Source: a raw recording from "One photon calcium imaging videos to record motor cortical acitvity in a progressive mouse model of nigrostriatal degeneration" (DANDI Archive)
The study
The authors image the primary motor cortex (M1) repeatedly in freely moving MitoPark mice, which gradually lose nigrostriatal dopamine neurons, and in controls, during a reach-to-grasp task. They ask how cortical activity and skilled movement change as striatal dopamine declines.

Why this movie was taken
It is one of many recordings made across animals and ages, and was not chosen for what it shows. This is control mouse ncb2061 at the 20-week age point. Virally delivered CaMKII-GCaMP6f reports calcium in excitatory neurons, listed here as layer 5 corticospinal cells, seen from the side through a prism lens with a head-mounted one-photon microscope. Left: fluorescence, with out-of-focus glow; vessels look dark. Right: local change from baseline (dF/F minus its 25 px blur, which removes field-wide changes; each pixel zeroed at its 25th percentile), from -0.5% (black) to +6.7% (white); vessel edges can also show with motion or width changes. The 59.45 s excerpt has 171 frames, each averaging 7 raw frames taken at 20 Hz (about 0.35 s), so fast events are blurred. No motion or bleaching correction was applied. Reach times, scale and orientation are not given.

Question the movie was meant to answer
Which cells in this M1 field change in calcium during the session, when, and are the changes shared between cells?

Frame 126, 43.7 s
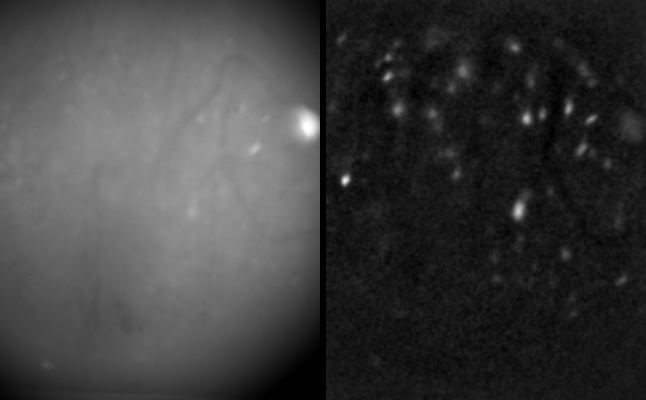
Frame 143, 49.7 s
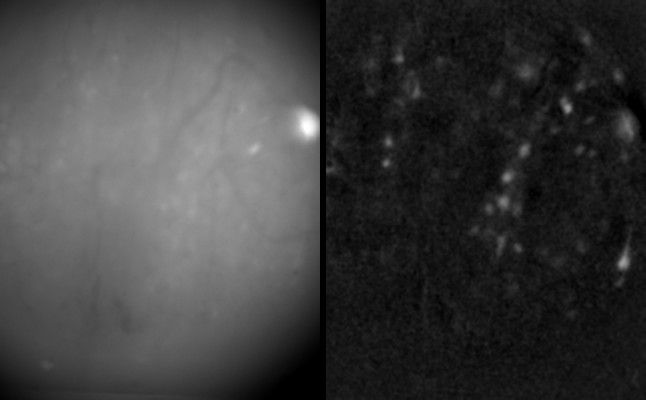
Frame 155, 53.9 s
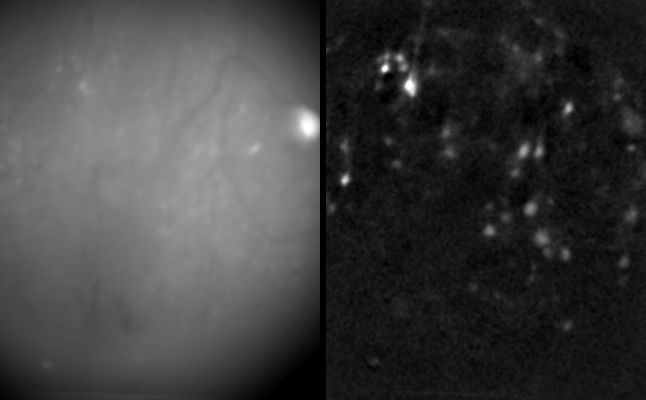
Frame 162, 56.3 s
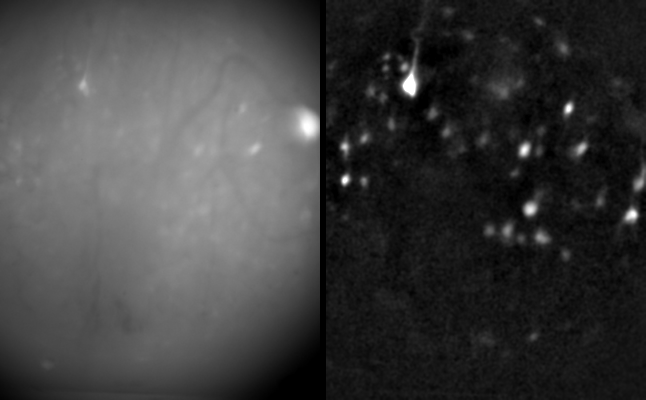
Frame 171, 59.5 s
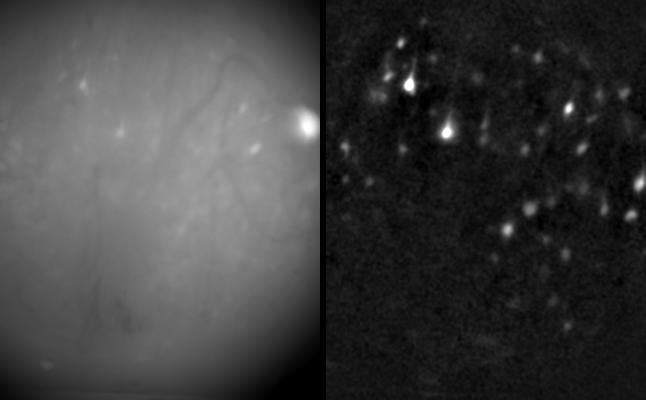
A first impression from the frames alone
The strongest events follow a weak prelude lasting seconds, then a jump. Seen: three of the brightest events share a form. The mid-field soma is modest at 33.9-35.7 s, then jumps to the ceiling near 37.1 s. The upper-left neuron is moderate at 52.5 s before its jump at 53.9 s. The left-of-centre neuron, which the notes describe as taking over from 57.4 s, is already weakly visible at the same place at 53.9-56.3 s, so it joins the 54 s wave faintly about 5 s before reaching the ceiling. Inference: these cells may move from sparse spiking to bursting when sustained input builds or dendritic regenerative events are engaged. GCaMP6f's supralinear response could exaggerate the step, and clipping hides the peak.

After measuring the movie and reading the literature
Bright cell flashes often build up first
Three of three named mouse motor-cortex cells glow weakly for seconds before their brightest moment, but across six movies large flashes are about as often followed as preceded by others, which suggests ordinary clustered activity, with the cause untested.

What could not be tested comes first: there are no spikes, voltage, 20 Hz frames or reach times, so burst switching and dendritic events stay open. The first reader's mechanism is neither shown nor excluded.

Three of three named cells do show activity before their brightest moment. In unclipped left-panel traces the upper-left neuron holds 4-5% for about 1.5 s, then climbs to 18% over 2.5 s; the display ceiling made that climb look like a step. The mid-field soma holds 2-3% for 3 s, then reaches 7.3%. The left-of-centre neuron makes three growing transients and is cut off by the clip end. Prelude and peak share a footprint (r 0.97-0.99) and motion is below 0.5 px. Inferred drive in the final step is about three times that in the prelude. Yet none of the three exceeds its own shuffled activity at p<0.05.

Does it generalise? I measured 92-163 cells in each of six movies. In this movie the largest event is preceded by another within 3.5 s in 58 of 91 cells against 42.5 expected, and the excess is not only the final wave (44 of 70 against 33.3). It is also one-sided here: preceded exceeds followed at all four decay constants. That speaks for the first reader. But the same mouse at 18 weeks reverses (46 preceded, 53 followed), control ncb2746 is below chance (37 of 114 against 45.0), and the six movies together are balanced: 204 preceded, 211 followed of 411. The pooled balance shifts with the assumed decay, toward following at 1.0 s and toward preceding at 2.2 s. Transients starting from raised calcium are not reliably larger, although the largest steps start raised slightly more often than expected.

My first null, frame shuffling, matched or exceeded the preludes in five of six movies, but a positive control showed it is insensitive; the preceded count found all 150 injected preludes and none without. I therefore lean on that count and its symmetry.

The best-supported account, about 0.6, is bouts of activity whose transients, lasting over a second, add together. Shared recruitment around 54 s may contribute, and so may indicator curvature: PMC8060029 found roughly linear responses for 1-5 spikes but excluded larger bursts. The visible apical trunk fits back-propagating spikes as well as dendritic ones.

Averaging seven frames can merge transients into a plateau but cannot create a three-second prelude.

The matching preprint, PMC13252005, analyses event rate, area, correlation and reach modulation; I found no prelude analysis in what I read, though its Figure 2 traces may contain such shapes. What is left as new is small: a shape in three cells and a bias in one recording.

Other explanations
1. Switch from sparse spiking to bursting or dendritic regenerative events (first reader). For: drive rises 3-4x in UL and MID; the UL apical trunk lights by frame 151 and brightens with the climb; one-sided excess in the main movie. Against: UL climbs over 2.5 s, LC grows by steps, one-sidedness is not repeated in the same mouse at 18 weeks. The trunk does not separate back-propagating from dendritic spikes. Untested; about 0.1 as the main cause.
2. Gradual input build-up or shared field-wide recruitment (e.g. a movement bout) that ramps cells up. For: several cells rise within 1-2 s around 54 s. Against as sole cause: main-movie excess remains for peaks before 50 s, 44/70 vs 33.3. Needs reach times. About 0.2, overlapping with bouts.
3. GCaMP6f curvature exaggerating a modest rate rise. PMC8060029 found roughly linear responses for 1-5 spikes and excluded larger bursts. A possible contributor, about 0.3, not exclusive.
4. Neighbour light or motion. Rejected for the main preludes (r 0.97-0.99, motion 0.5 px or less); holds only for LC's 51 s glow.
5. Display, averaging or excerpting. Clipping made UL look like a step. Averaging 7 raw frames can merge separate transients into a plateau and hide a faster jump, but not create a 3 s prelude. The clip end truncates LC and hides what follows late events.

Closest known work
Nearest opened: PMC13252005, apparently the same experiment; measures transient rate and area in these recordings. Left as new: only the shape description of three cells and the preceded/followed counts.
- PMC8060029 (opened): spikes with GCaMP6 in V1 layer 2/3; roughly linear for 1-5 APs, most 1 AP events missed at low false-positive rates. Same: how small and large steps map to spikes. Differs: area, layer, two-photon.
- PMC12192352 (opened): one-photon GCaMP6f in deep macaque SMA/M1; event rate, interval CV, amplitude. No prelude analysis in passages read.
- PMC6974354 (opened): layer 5 soma-dendrite GCaMP; coupled events attributed to bursts or tuft depolarisation. Differs: V1, no seconds-long preludes in passages read.
- PMC10175564 (opened): corticospinal GCaMP7f in forelimb learning; no such analysis in passages read.
- PMC10952267 (not opened): abstract on irregular 'ground state' spiking with faster modes; a lead only.

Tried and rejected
- Frame shuffle as the decisive null: rejected after the positive control showed it is weak. MitoPark ncb2696 exceeds it anyway (0.29 vs 0.17).
- Shared 54 s wave as the whole reason for the main-movie excess: rejected, 44/70 vs 33.3 for peaks before 50 s.
- A check counts left out events ending after about 55 s, including the UL and LC peaks; preceding was recounted with them in a check, and following cannot be counted there.
- Larger steps from raised baseline: rho null in 6 of 6 movies. Median elevated/base step ratios 1.38, 1.18, 1.55, 0.91, 1.28, 1.25, above 1 in 5 of 6, on few cells with uncontrolled selection.
- Largest step starting elevated: 109/430 vs 85.1 expected, excess in all six; summation in bouts can do this.
- Peak against prelude fraction: rho 0.29 (p=0.0016) and 0.21 (p=0.017) in ncb2061, not significant in the other four.
- Pre vs post drive: ncb2696 higher before (p=0.006, tau 1.7), ncb2746 lower before (p=0.0009, tau 1.3).
- Motion and repeated frames: not the cause.
- Could not run: 20 Hz traces, reach alignment, spikes or voltage.

